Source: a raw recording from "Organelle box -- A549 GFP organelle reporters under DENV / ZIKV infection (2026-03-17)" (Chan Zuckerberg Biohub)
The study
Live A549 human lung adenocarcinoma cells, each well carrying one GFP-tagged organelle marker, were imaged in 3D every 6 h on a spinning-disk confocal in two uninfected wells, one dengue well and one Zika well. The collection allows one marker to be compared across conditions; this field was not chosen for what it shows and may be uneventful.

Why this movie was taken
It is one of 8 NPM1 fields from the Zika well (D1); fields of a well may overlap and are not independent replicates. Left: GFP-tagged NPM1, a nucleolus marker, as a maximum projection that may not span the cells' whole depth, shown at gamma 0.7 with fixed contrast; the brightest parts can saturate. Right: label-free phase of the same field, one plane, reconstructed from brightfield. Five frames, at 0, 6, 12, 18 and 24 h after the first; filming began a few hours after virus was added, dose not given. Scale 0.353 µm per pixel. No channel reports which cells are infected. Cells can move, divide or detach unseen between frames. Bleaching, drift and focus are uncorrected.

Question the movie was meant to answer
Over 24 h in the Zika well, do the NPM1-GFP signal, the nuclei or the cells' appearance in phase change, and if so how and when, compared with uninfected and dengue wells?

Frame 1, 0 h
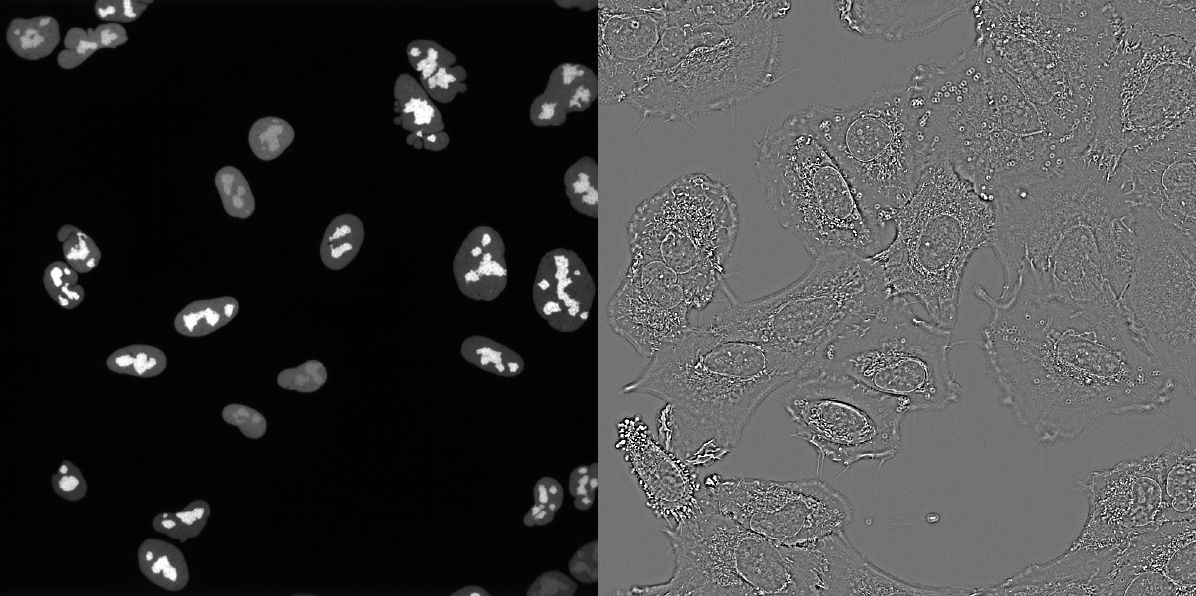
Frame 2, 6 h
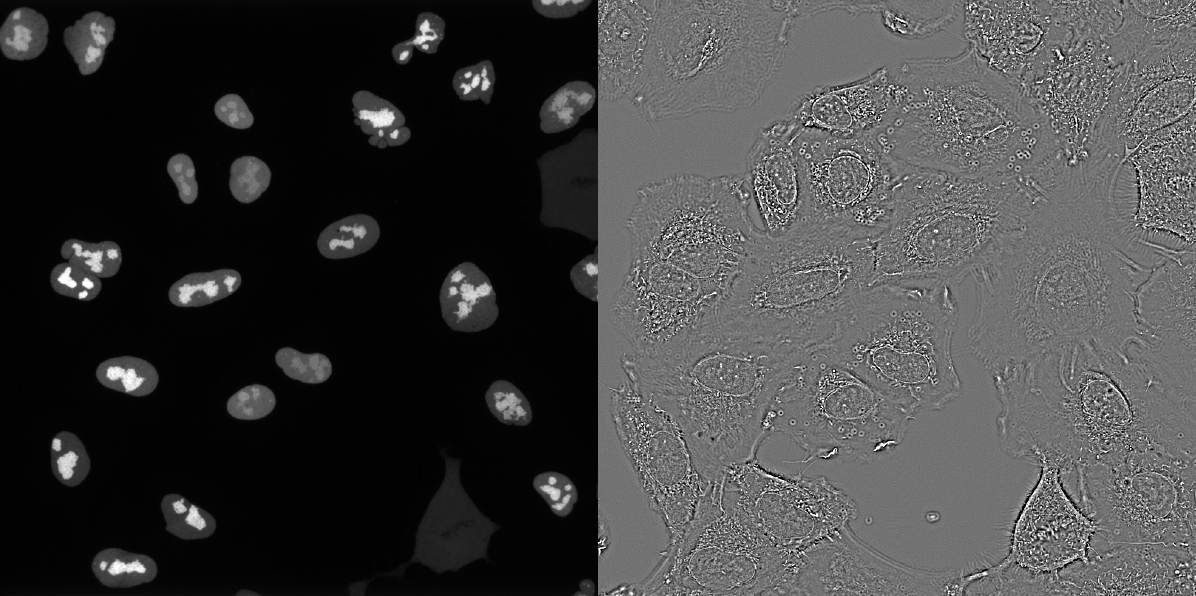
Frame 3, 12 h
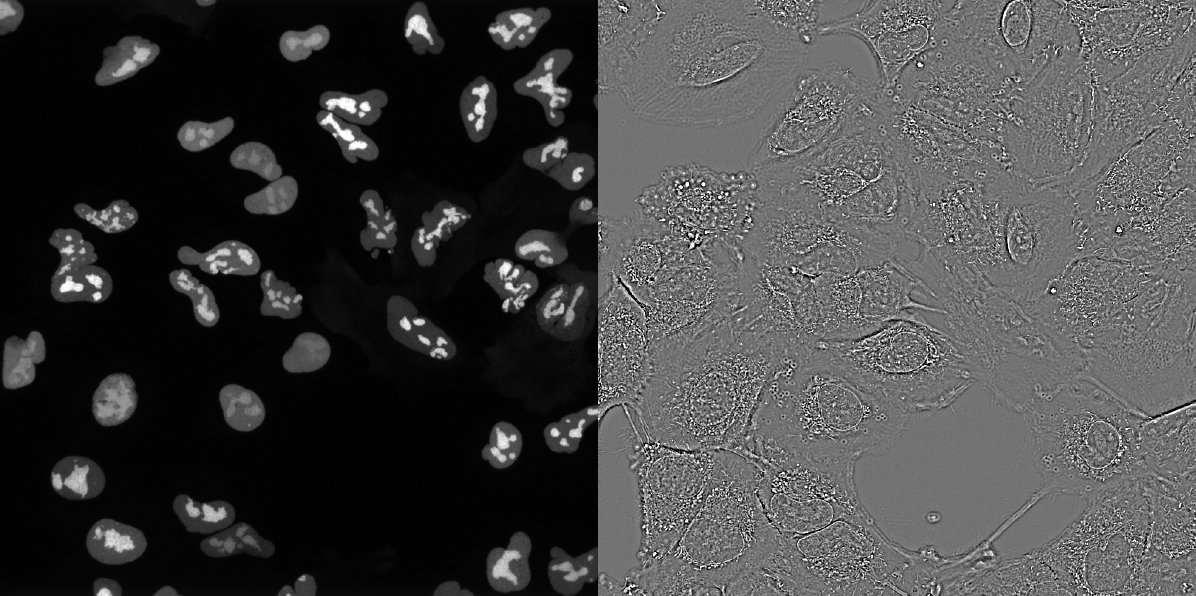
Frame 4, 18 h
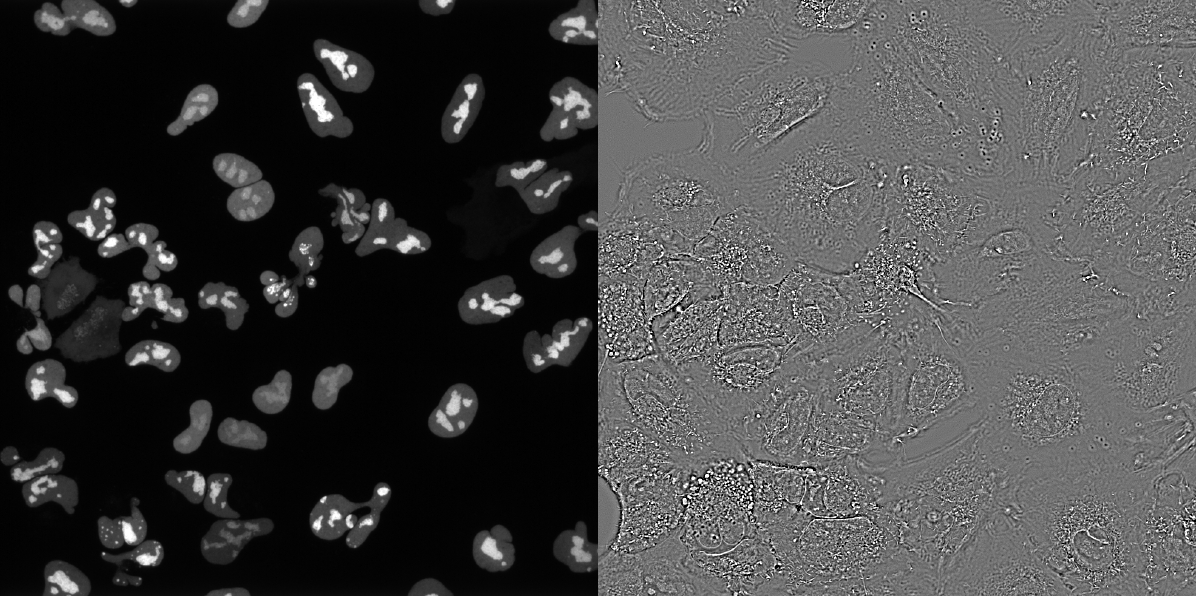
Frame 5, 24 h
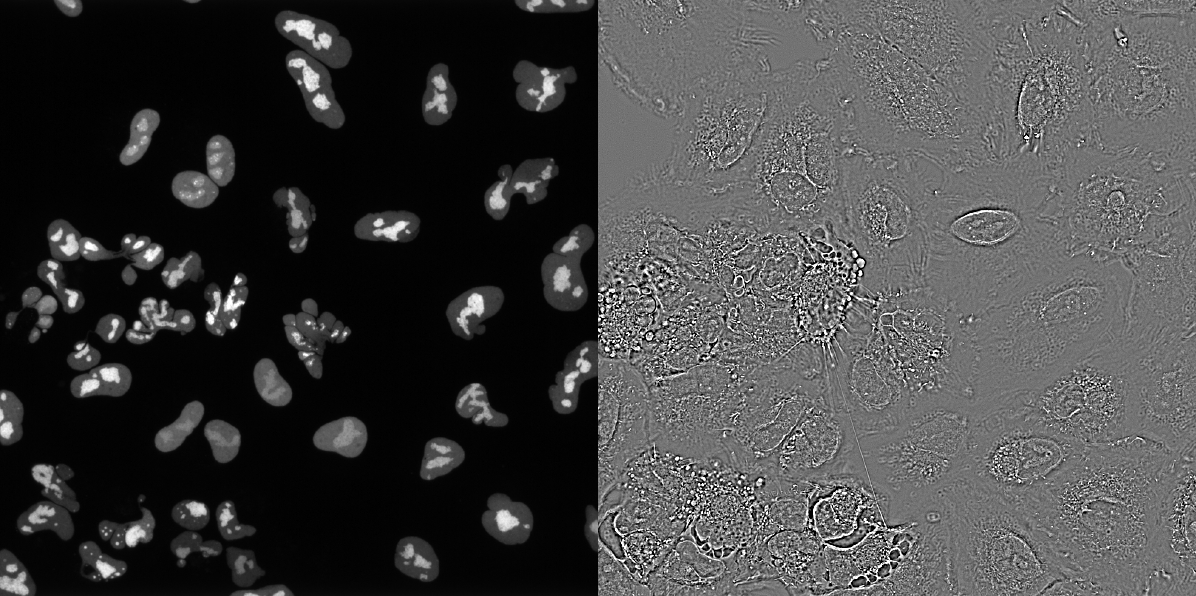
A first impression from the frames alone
Segmented nuclei and vesicle-packed cytoplasm emerge together in two patches, while nucleoli keep NPM1. Seen: from 12 to 24 h nuclei in these patches become horseshoe-shaped, multilobed or strung on strands, and by 24 h overlying cells are packed with rounded vesicles. Most lobes still hold bright NPM1, and right-hand cells stay mostly flat. Known: Zika remodels perinuclear ER and can cause ER-derived vacuoles. Inference: a local focus of infection may deform the nucleus from outside without dispersing the nucleolus. Crowding, a stressed lineage or faulty mitosis could also cause it. The excess of indented nuclei over uninfected fields is one of degree.

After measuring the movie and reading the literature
Zika-well nuclei become lobed, keeping their nucleoli
After 24 hours in one Zika-exposed well, 37 of 89 measured lung-cell nuclei were lobed or beaded, against 5 of 50 in two uninfected fields, most strikingly in two patches of vesicle-rich cells, and their nucleoli still held the protein NPM1.

What cannot be tested comes first: no channel marks infected cells, there is one Zika well, and six-hour gaps forbid following a nucleus through division. That infection is the cause, and how it acts, are inferences.

What is seen is a change in nuclear shape. The main movie starts with smooth ovals (0 and 5 % lobed at 0 and 6 h) and reaches 32, 46 and 39 % at 12, 18 and 24 h. At 24 h two left patches hold 10/13 lobed nuclei against 3/20 elsewhere, with coarser phase texture and visible rounded bodies. The patches were chosen by eye. They are the strongest part of a field-wide change, not its only site.

It repeats in the same well: 15/29 and 9/27 lobed at 24 h in two further Zika fields, against 3/21 and 2/29 uninfected and 4/21 dengue. At matched high local density Zika still exceeds uninfected, 46/87 against 6/44 (18 and 24 h pooled, so cells recur). Two results narrow the claim. Dengue at 12 h is as lobed as Zika (7/20 v 21/81), so only the late excess separates them, on one dengue field. And texture and lobing correlate in some uninfected frames too (0.75, 0.48, 0.49), while within the patch the link is weak. The patch pairing is real as a description but not a Zika-specific coupling.

NPM1 stays nucleolar: contrast 5.8 in lobed Zika nuclei, 6.0 in unlobed Zika and 5.7 in unlobed uninfected ones, though 6.3 in the nine lobed uninfected. Zika-infected neural progenitors lose about 40 % of this signal. A modest loss could hide here.

Maximum projection can fuse overlapping or tilted nuclei into lobed outlines, especially in thick patches, and saturation can mask NPM1 loss; no z-stack is available to check. It is unlikely to be the whole story: lobed nuclei are also commoner in low-texture surroundings (14/48 v 2/46) and control movies share the same processing. One phase plane cannot separate vesicles from droplets or blebs.

Horseshoes suggest pushing by a perinuclear compartment; beads, strands and small fragments suggest faulty mitosis, as do diffuse-GFP cells in the upper patch at 18 h, although controls have such cells too. The nearest paper opened reports multilobed nuclei in Zika-infected neural progenitors, attributed to mitotic catastrophe, with near-normal nuclei in U-2 OS, Vero and HEK293. What is left as new is A549 and the retained nucleoli; ten searches of open papers found no report, which is not proof of none. Infection and lamin staining, filming through mitosis and replicate wells would decide.

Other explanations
Causes (sharing the remaining 25 %):
1. Well or clone effect unrelated to virus, about 15 %. For: one Zika well. Against: low lobing at 0-6 h (6/93), rise in 3 of 3 fields.
2. Crowding or projection of thick, overlapping cells, about 10 % as main cause. For: patch denser than rest (0.29 v 0.21); un-infected lobing is highest in the densest bin. Against: density-lobing rho 0.07-0.16 in the main movie at 12-24 h; density-matched excess; lobed nuclei in low-texture surroundings 14/48 Zika v 2/46 uninfected.
Mechanisms:
3. Faulty mitosis. For: strands and beads; 2-4 small objects per Zika field at 18-24 h v 0 uninfected and 0-1 dengue; diffuse-GFP cells in the upper patch at 18 h; published precedent. Against: diffuse-GFP cells also in controls; ZIKV_6 already had 1-2 small objects at 0-6 h; precedent found it mild in three non-neural lines. Not testable at 6 h spacing.
4. Outside pushing. For: horseshoe nuclei around granular cytoplasm. Against: texture does not track lobing at 12 h (rho -0.04), and many lobed nuclei lie in low-texture surroundings.
5. Apoptosis. For: some rounded, blebbed cells and debris. Against: nucleolar NPM1 kept. Untested by any death marker.

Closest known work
PMC9093132 (passages opened), nearest: Zika gives multilobed nuclei, micronuclei and bridges in human neural progenitors from 12 hpi, about 60-70 % multilobed at 24 hpi v <10 % mock, nuclei at the edge of an NS1-rich centre, reduced by roscovitine. Same: shape, rough timing, mock level. Differs: fixed neural cells; nuclei in U-2 OS, Vero and HEK293 were much nearer normal. Left as new: A549, with live NPM1 showing nucleoli retained.
PMC5709411 (passages opened): Zika cuts nucleolar NPM1 by about 40 % in rat neural progenitors; here it stays nucleolar.
PMC5303270 (passages opened): Zika and dengue cause extra centriolar foci and, in some lines, multipolar spindles.
PMC6971992 (review, passages opened): Zika ER-derived vacuoles and paraptosis-like death, citing Monel 2017.
PMC8699624, PMC10754076 (queried, no match) and PMC13517270 (queried, no relevant passage): perinuclear replication compartments.
PMC9431523 (passages opened): Zika cytopathic effect in A549 by impedance; no nuclear shape in the passages read.
From memory, not available: Cortese 2017, Monel 2017.

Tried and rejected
Solidity as the main score: merges touching nuclei, so opening residue was used. Whole-field phase standard deviation: 33.0-35.0 in Zika fields but also 34.7 in un2_7 at 24 h, so not specific. Registration for lineages: shifts inconsistent, rejected. Texture-lobing correlation as a Zika sign: also in controls, rejected. 'Patches only': rejected. 'Lobing precedes vesicles': dropped, because patch texture is already slightly raised at 12 h (6.4 v 5.4) and dengue is equally lobed then.

